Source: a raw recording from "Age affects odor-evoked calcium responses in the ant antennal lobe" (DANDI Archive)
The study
The authors image calcium in the antennal lobe of living clonal raider ants (Ooceraea biroi) of about two weeks (nurse-like) or two months (forager-like), giving five general odorants, two alarm pheromones or paraffin oil solvent, and ask whether odour coding differs with age.

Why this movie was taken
It is one of many recordings across ants, odours and two concentrations (3% and 48%). Here a 61-day-old clonal line B worker gets 3% ethylpyrazine, a general odorant, triggered from 2.4 to 7.4 s. GCaMP6s (brighter when calcium rises) labels Orco-positive olfactory sensory axons in the glomeruli of the right antennal lobe; up is lateral, right is anterior, though the picture may be rotated or mirrored. Two-photon, 40 volumes 1.21 s apart, 0 to 47.18 s; pixels 0.385 µm. Top row: mean of 4 planes 25-70 µm deep; bottom: 4 planes 85-130 µm deep. Left: fluorescence, contrast set separately for each row. Right: dF/F against the first 3 volumes (dark grey none, brighter a rise, black a fall). Only 8 of 33 planes are used, so some glomeruli are missed. Frames are aligned in x and y only; depth shifts can give flicker or mottling, and bleaching slow dimming. The recording was not chosen for its content and may be uneventful.

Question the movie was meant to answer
Does calcium in the glomeruli change around the odour pulse, and if so where, when and in which direction, as distinct from movement or bleaching?

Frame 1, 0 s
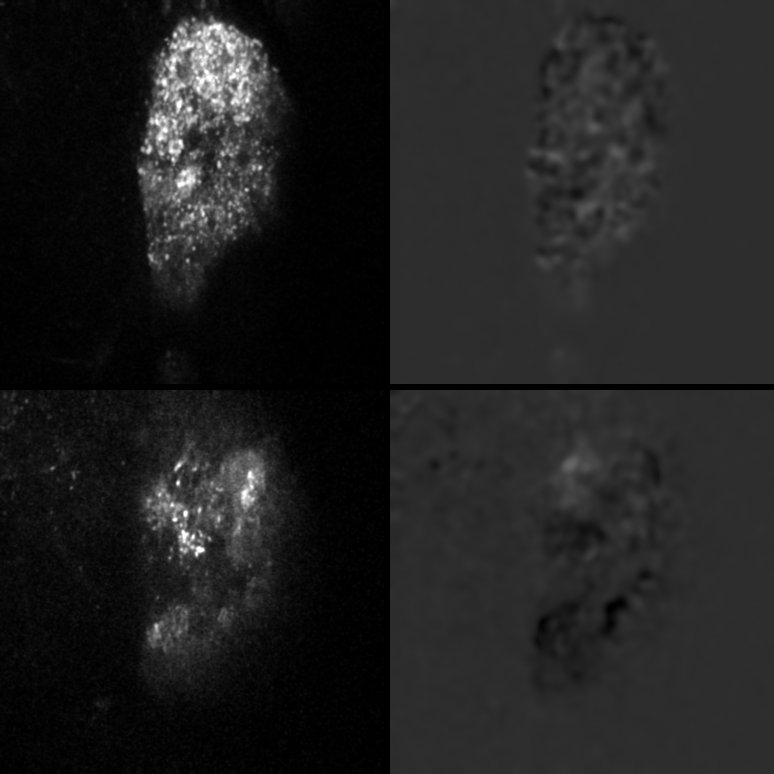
The antennal lobe is the ant's first odour relay. Olfactory sensory neurons in the antenna send axons here, and in insects generally those expressing the same receptor converge on one glomerulus, where they synapse onto projection neurons and local interneurons. Odorant binding to receptor-Orco channels depolarises the neurons, and calcium enters their terminals to drive transmitter release. GCaMP6s in these Orco-positive axons therefore reports sensory input, not the lobe's output. The experiment asks which glomeruli ethylpyrazine recruits in this older, forager-like worker.

The lobe is at rest, with the trigger 2.4 s away. Resting GCaMP6s fills the superficial lobe with densely packed, punctate axon terminals, strongest at its presumed lateral end. The deeper planes hold fewer labelled patches, with bright points that may be axon bundles or large varicosities.

The shallow neuropil shows only fine mottling. Deeper, one laterally placed patch is slightly above baseline, while dark crescents and patches lie mostly toward the medial end. Because this volume is part of its own baseline, these mean only that signal differs across the first three volumes. The edge-hugging crescents suggest slight tissue movement; the diffuse patch could be depth drift or spontaneous activity. None can be an odour response yet.

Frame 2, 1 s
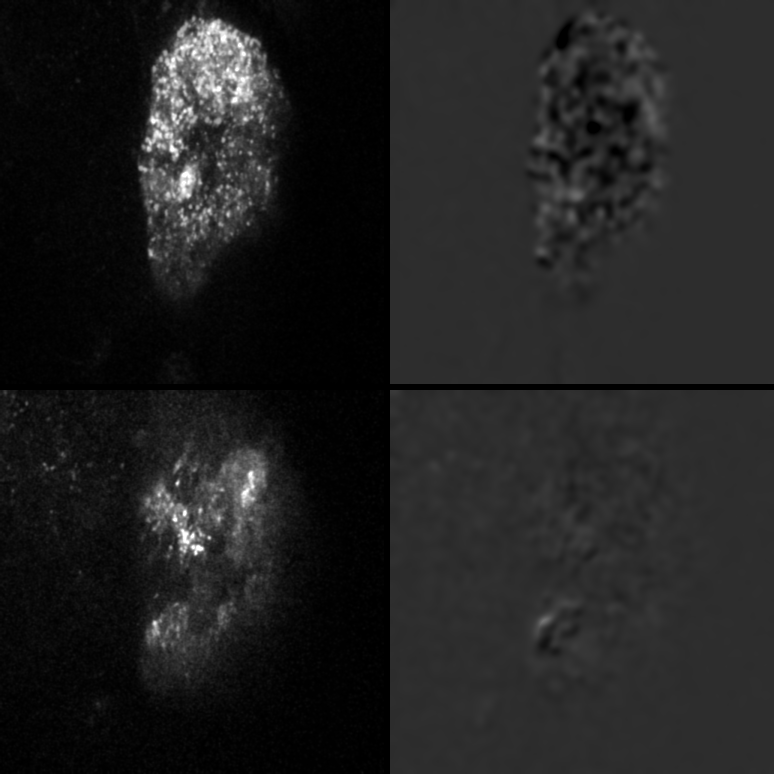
The sensory terminals are still at rest, about a second before the trigger, and what changed is probably the tissue's position rather than their calcium. In the deeper neuropil, the laterally placed patch and most of the dark crescents from 0 s have faded together, leaving a small paired bright and dark rim around one medial glomerulus-like patch. Adjacent gain and loss along an edge is what a slightly displaced structure produces, whereas receptor-driven input should brighten a whole glomerulus.

The superficial terminals now show coarser mottling, with dark spots scattered among weakly bright ones, and the compact cluster near mid-lobe looks more elongated, as if cut at a slightly different depth. Haemolymph pulsation or muscle activity could cause such a shift. The early deep patch therefore looks more like drift, though a brief spontaneous calcium rise is not excluded. This sets the flicker that an odour response must exceed and outlast.

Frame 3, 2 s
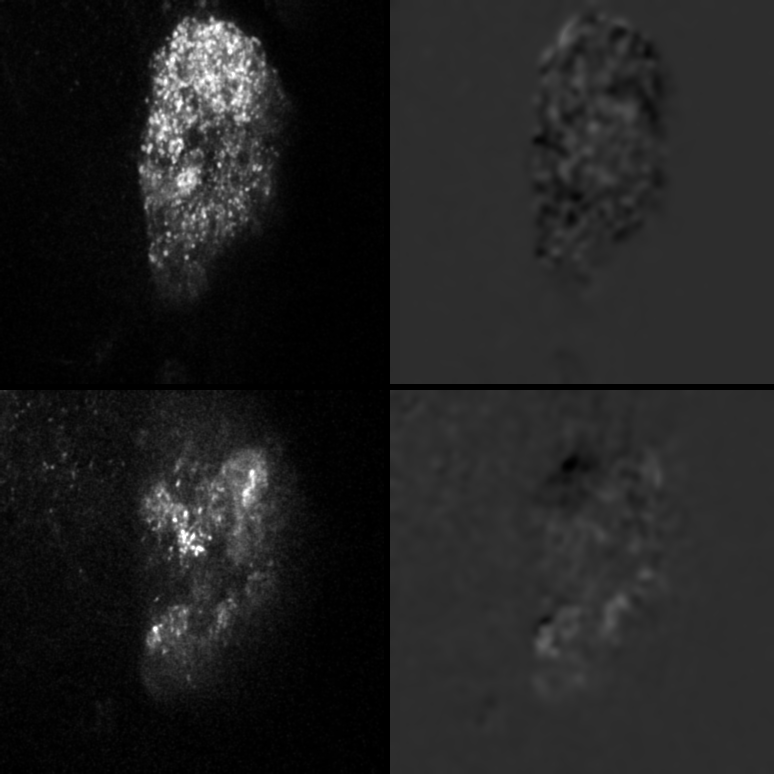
The sensory terminals give no clear odour response yet, although this volume begins essentially at the 2.4 s trigger. Any odour would still have to reach the antenna, open receptor-Orco channels and raise terminal calcium.

The deep neuropil now reverses its 0 s pattern. The lateral patch that began above baseline is below it, while two medial glomerulus-like groups that included dark crescents are modestly above. Because these three volumes define the baseline, their deviations must roughly cancel, so the reversal is partly arithmetic. Loss at one end with gain at the other suits slow tilt or depth drift. The lateral fall could also be a spontaneous calcium rise decaying, and the medial gain the first trace of input; persistence would favour the latter.

Superficially, bright and dark margins have swapped and the mid-lobe cluster looks rounder again, supporting movement. Any input arriving within this volume would slightly raise the baseline and make later responses look smaller.

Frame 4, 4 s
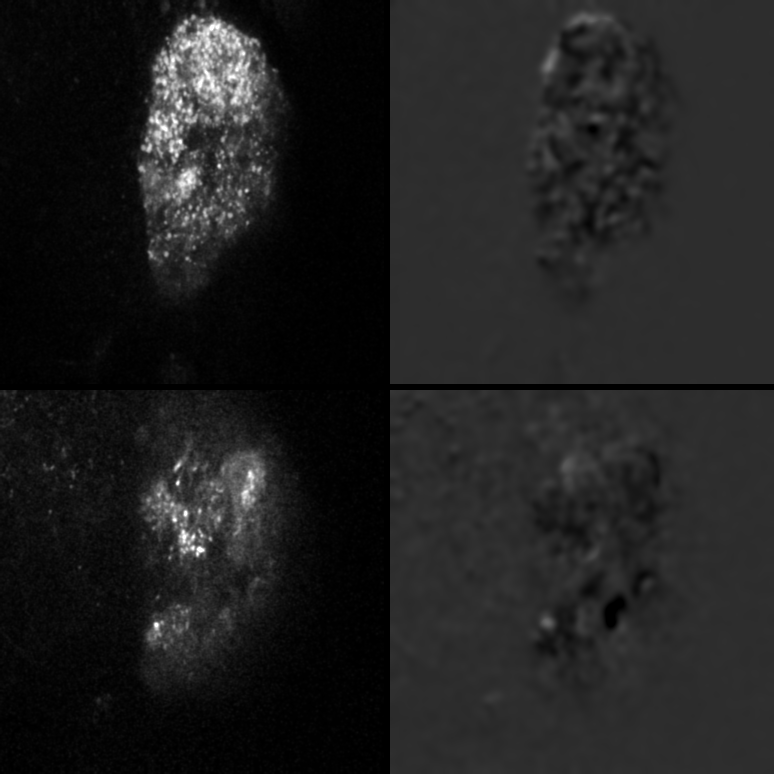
About 1.2 s into the triggered pulse, the sensory terminals show no convincing glomerulus-wide calcium rise. The medial gain in the deep neuropil at 2 s did not persist, which weakens the idea that it was early odour input. One of those glomerulus-like groups, toward the anterior side, has instead fallen sharply below baseline and lost its distinct texture in the raw signal, while the other keeps only a small bright spot beside dark patches.

The lateral deep patch is modestly above baseline again, so the lobe resembles its 0 s pattern. Short linear processes, probably axon bundles, have come into clearer view there, and the superficial lobe has a bright lateral margin with mottling inside. Together these favour tissue shifting in position and depth. The focal medial fall could still be a real drop in terminal calcium, from odour suppression of spontaneous firing or presynaptic inhibition; it would need to last through the pulse to support that.

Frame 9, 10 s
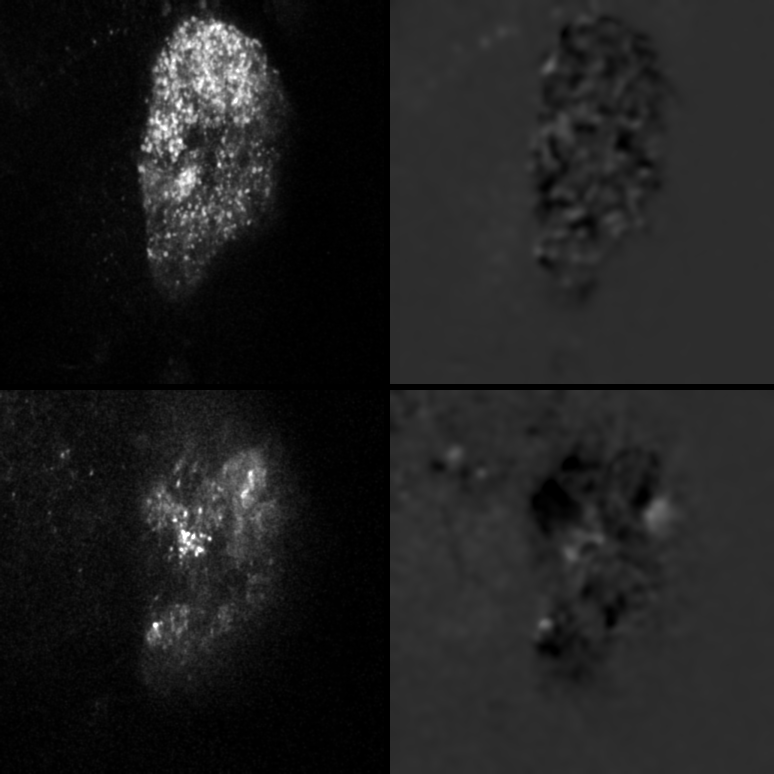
The terminals of one glomerulus at the anterior margin of the deep neuropil probably begin a real calcium rise just after the triggered pulse ends. They sit at baseline at 7 s, then gain about 13% by 8 s and 24% by 10 s. A second ethylpyrazine trial in this ant raises the same spot at the same time and a propionic acid trial does not, so receptor input is likelier than displacement. The lag of about 6 s from the trigger is too long for receptor transduction alone; it probably includes odour travel to the antenna, though an offset response is possible.

The rest of the lobe shows no sustained response. The deep lateral patch brightened at 7-8 s, but by 10 s it is below baseline and the axon-like processes there have faded. GCaMP6s usually decays over a second or more, so a plunge below baseline within one volume suggests that tissue left the sampled depths. The posterior-lateral group loses signal with it. Spots outside the lobe brightened from 6 s, and also do so around the propionic acid pulse, so odour-specific input does not explain them. The medial fall seen at 4 s reversed at 5 s, returned at 6-7 s, eased at 8 s and was back by 10 s, arguing against sustained odour suppression. The superficial terminals show only mottling.

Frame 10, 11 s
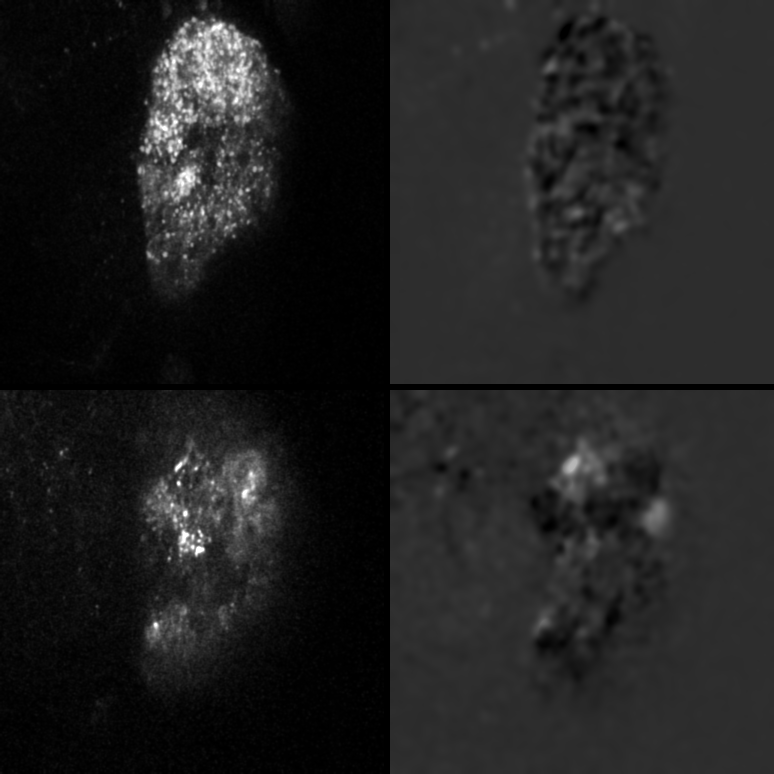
The deep lateral patch is probably moving in and out of the sampled depths rather than answering the odour. About 3.5 s after the triggered pulse, it flips from below to clearly above baseline within one volume, and its sharp axon-like streaks return in the raw signal. Fresh receptor input could raise terminal calcium that fast, but it should brighten structures already visible, not restore processes that had dropped out of view. The neighbouring posterior-lateral group also regains much of its lost signal and texture, which suits the tissue swinging back.

The anterior marginal glomerulus behaves differently: its gain keeps climbing, from about 24% to 33%, while the lateral patch reverses. A steady climb is what calcium building up under continuing receptor drive would give. The glomerulus is much dimmer at rest than its lateral neighbour, so a small lasting displacement could also give a large dF/F, but the same ant's second ethylpyrazine trial shows the same climb at the same time, which makes displacement unlikely. The superficial terminals remain mottled, with only a weak gain toward their anterior-medial margin.

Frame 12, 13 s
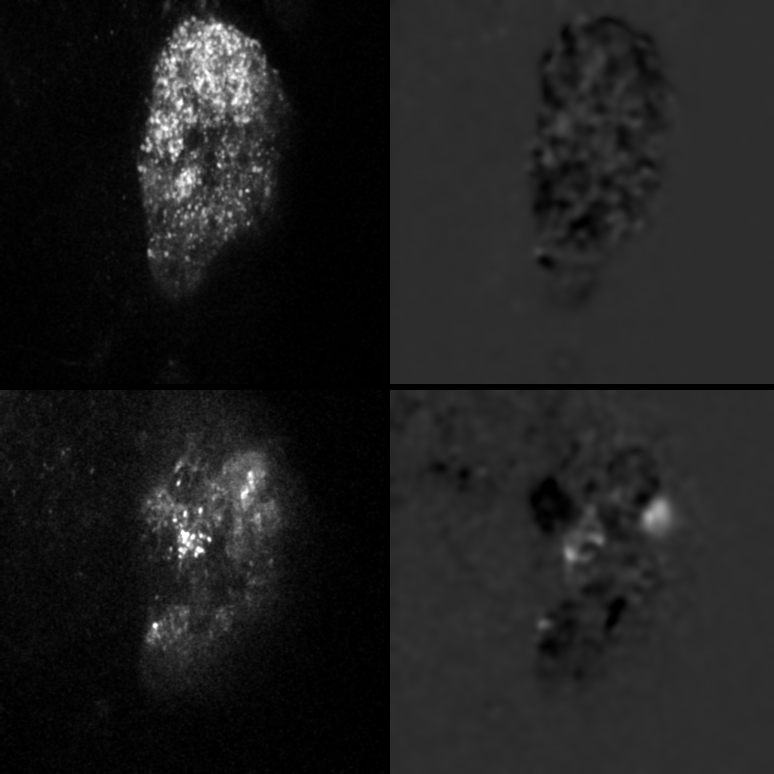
The sensory terminals of the anterior marginal glomerulus now carry a strong, slow calcium rise. About 6 s after the triggered pulse, the gain fills a compact patch about 10 µm across, glomerulus-sized, and has grown from 33% at 11 s to about 54%. It grew whether the deep lateral patch stayed high, at 12 s, or fell to baseline, at 13 s, so the two do not move together. The same glomerulus is bright at this time in the ant's second ethylpyrazine trial and not with propionic acid, so a chance shift of this edge is unlikely. In carpenter ants, some projection-neuron responses also peak after the odour ends and return over several seconds (PMC2841603); here lingering odour, prolonged receptor firing or slow calcium clearance could sustain the input.

The rest of the lobe still behaves like moving tissue. As the lateral gain and its axon-like streaks fade, the posterior-lateral group darkens sharply and a partial bright rim appears around the central varicosities. The superficial anterior-medial gain survives to 12 s but is largely gone by 13 s, leaving mottling and no sustained response there.

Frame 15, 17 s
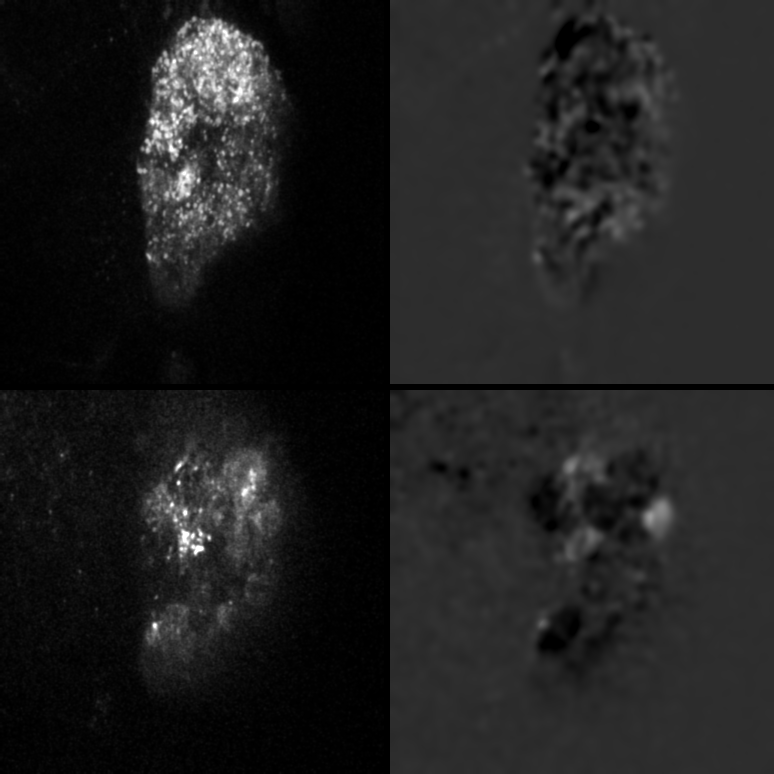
One glomerulus of sensory terminals at the anterior margin of the deep neuropil still holds raised calcium, nearly 10 s after the triggered pulse. It keeps the same compact shape and place, 43-54% above baseline from 13 to 17 s, while the posterior-lateral group beside it recovers partly at 15 s, darkens again at 16 s and weakens its loss by 17 s. GCaMP6s decay alone would normally have dimmed a signal left over from a brief pulse, so the plateau implies continuing receptor firing, perhaps from lingering odour. A lasting shift that brought a neighbouring glomerulus into these planes could also give a plateau, but the same one appears at the same time in this ant's second ethylpyrazine trial and not with propionic acid.

The superficial lobe increasingly departs from its baseline position: its posterior-lateral edge darkens while its anterior and anterior-medial margins gain. The deep marginal patch does not grow with this shift, which also argues against simple displacement. Deeper, the lateral patch and its axon-like streaks return as a medial group darkens, again suggesting tilt.

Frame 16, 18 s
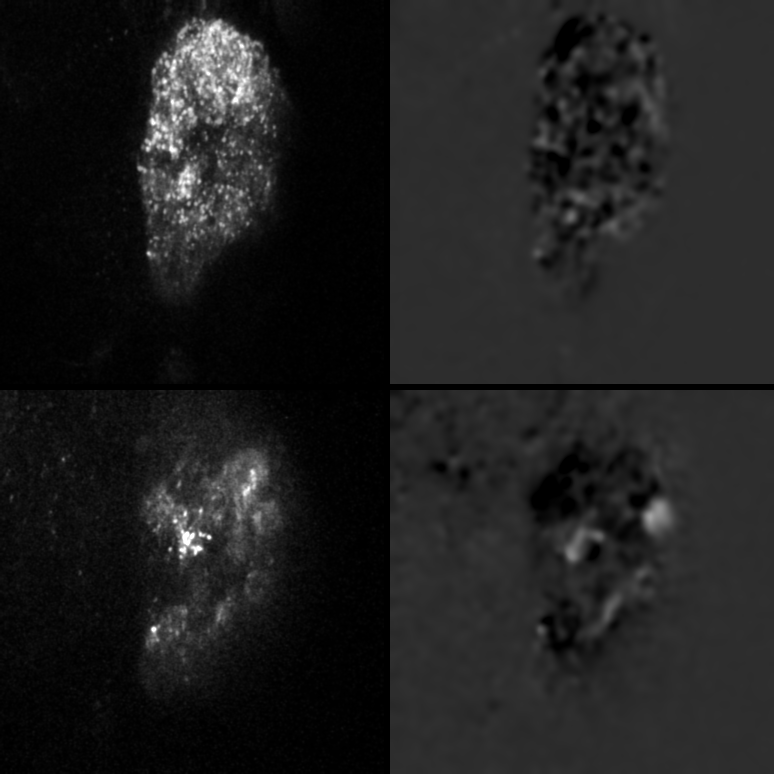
The sensory terminals in the anterior marginal patch of the deep neuropil seem to hold their raised signal while the tissue around them swings again. The patch keeps its shape, place and strength about 11 s after the triggered pulse. Over the same interval the deep lateral patch drops from above to below baseline, and its axon-like streaks vanish from the raw signal, merging its loss with that of the posterior-lateral group. A calcium decay should dim those processes rather than erase them within one volume, so they have probably left the sampled depths.

Medially, the dark group partly recovers and a thin bright band appears along its anterior side, while the central varicosities form a bright rim beside a dark spot, both typical of displaced edges. The marginal patch's indifference to this swing favours a sustained calcium rise, although a slower, lasting shift remains possible. Superficially, the anterior-medial gain weakens, so the departure I described at 17 s was not steady.

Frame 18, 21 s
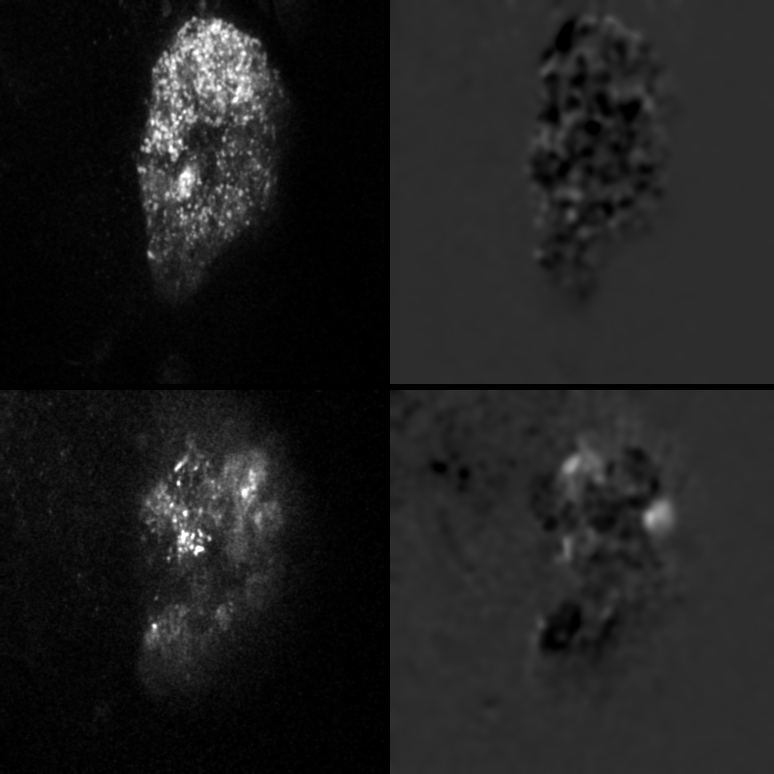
The deep neuropil swings back to a position it has visited before, while the sensory terminals of the anterior marginal patch keep their raised signal, over 13 s after the triggered pulse. At 19 s the lateral and posterior-lateral tissue is still below baseline; by 21 s the lateral patch is bright, its axon-like streaks are sharp again, and much of the neighbouring loss has lifted. The medial group instead darkens and the band along its anterior side disappears. This pairing of lateral gain with medial loss repeats the pattern at 17 s, so the tissue probably tilts between similar positions, perhaps driven by muscle or haemolymph pumping.

The marginal patch has nearly the same shape and strength in both positions, so this fast tilt does not explain it. Its lack of decay is still unusual for a brief pulse; because this ant's second ethylpyrazine trial holds the same glomerulus up just as long, prolonged receptor firing or odour lingering at the antenna is likelier than a slow shift of the tissue. The superficial terminals show only changing mottling.

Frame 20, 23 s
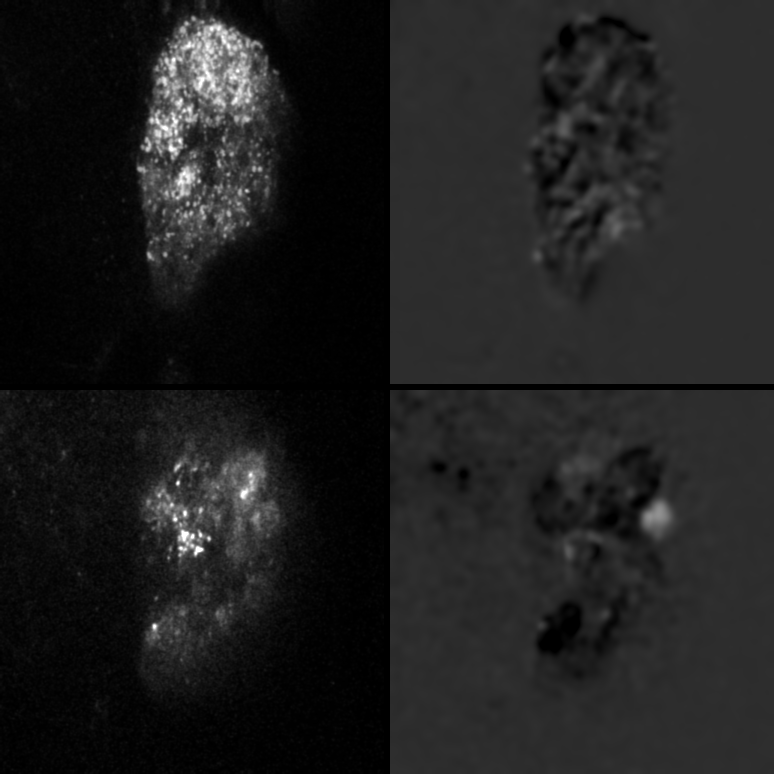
The sensory terminals in the anterior marginal patch of the deep neuropil still seem to hold raised calcium, more than 15 s after the triggered pulse, while the lobe shifts into another position. The patch keeps its shape and strength through 22 and 23 s. The deep lateral patch stays bright at 22 s, then falls close to baseline by 23 s as its axon-like streaks break into dimmer points.

The medial group does not recover as the lateral gain fades; its loss deepens. That corrects my 21 s idea of a tilt between two similar positions: movement probably has several components. A medial fall in calcium is possible, but this group has already changed repeatedly with the tissue.

The superficial terminals are evenly mottled at 22 s, but at 23 s they show a dark lateral edge, aligned bright and dark streaks, and a gain at the anterior-medial margin. Displacement explains this abrupt pattern better than receptor input, though the marginal gain needs to persist to judge it.

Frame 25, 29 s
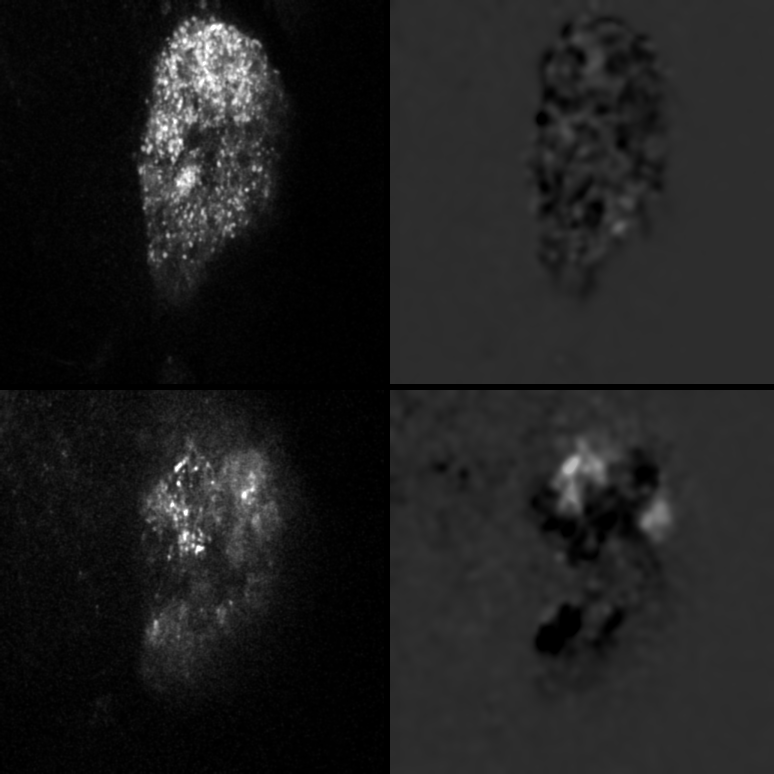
The deep neuropil probably moves further from its baseline depth, bringing axon-like processes into the sampled planes as neighbouring glomerular tissue leaves them. The lateral patch rises at 24 s, disappears at 25 s, returns by 27 s and is strongest at 29 s, when its streaks are also sharp in the raw signal. From 27 s the loss spreads through the tissue around it, including the central varicosities, and the medial group darkens again. Branched gain beside broad loss suits displacement; firing in these axons with presynaptic inhibition of their neighbours could look similar, but would not readily explain streaks vanishing and reappearing.

The sensory terminals of the anterior marginal patch remain above baseline almost 22 s after the triggered pulse, though the patch looks slightly weaker and less round than at 23 s. Slow calcium clearance or this movement could cause that.

The superficial anterior-medial gain fails its persistence test: it vanishes at 24 s and is only faint at 29 s, so it was probably displacement.

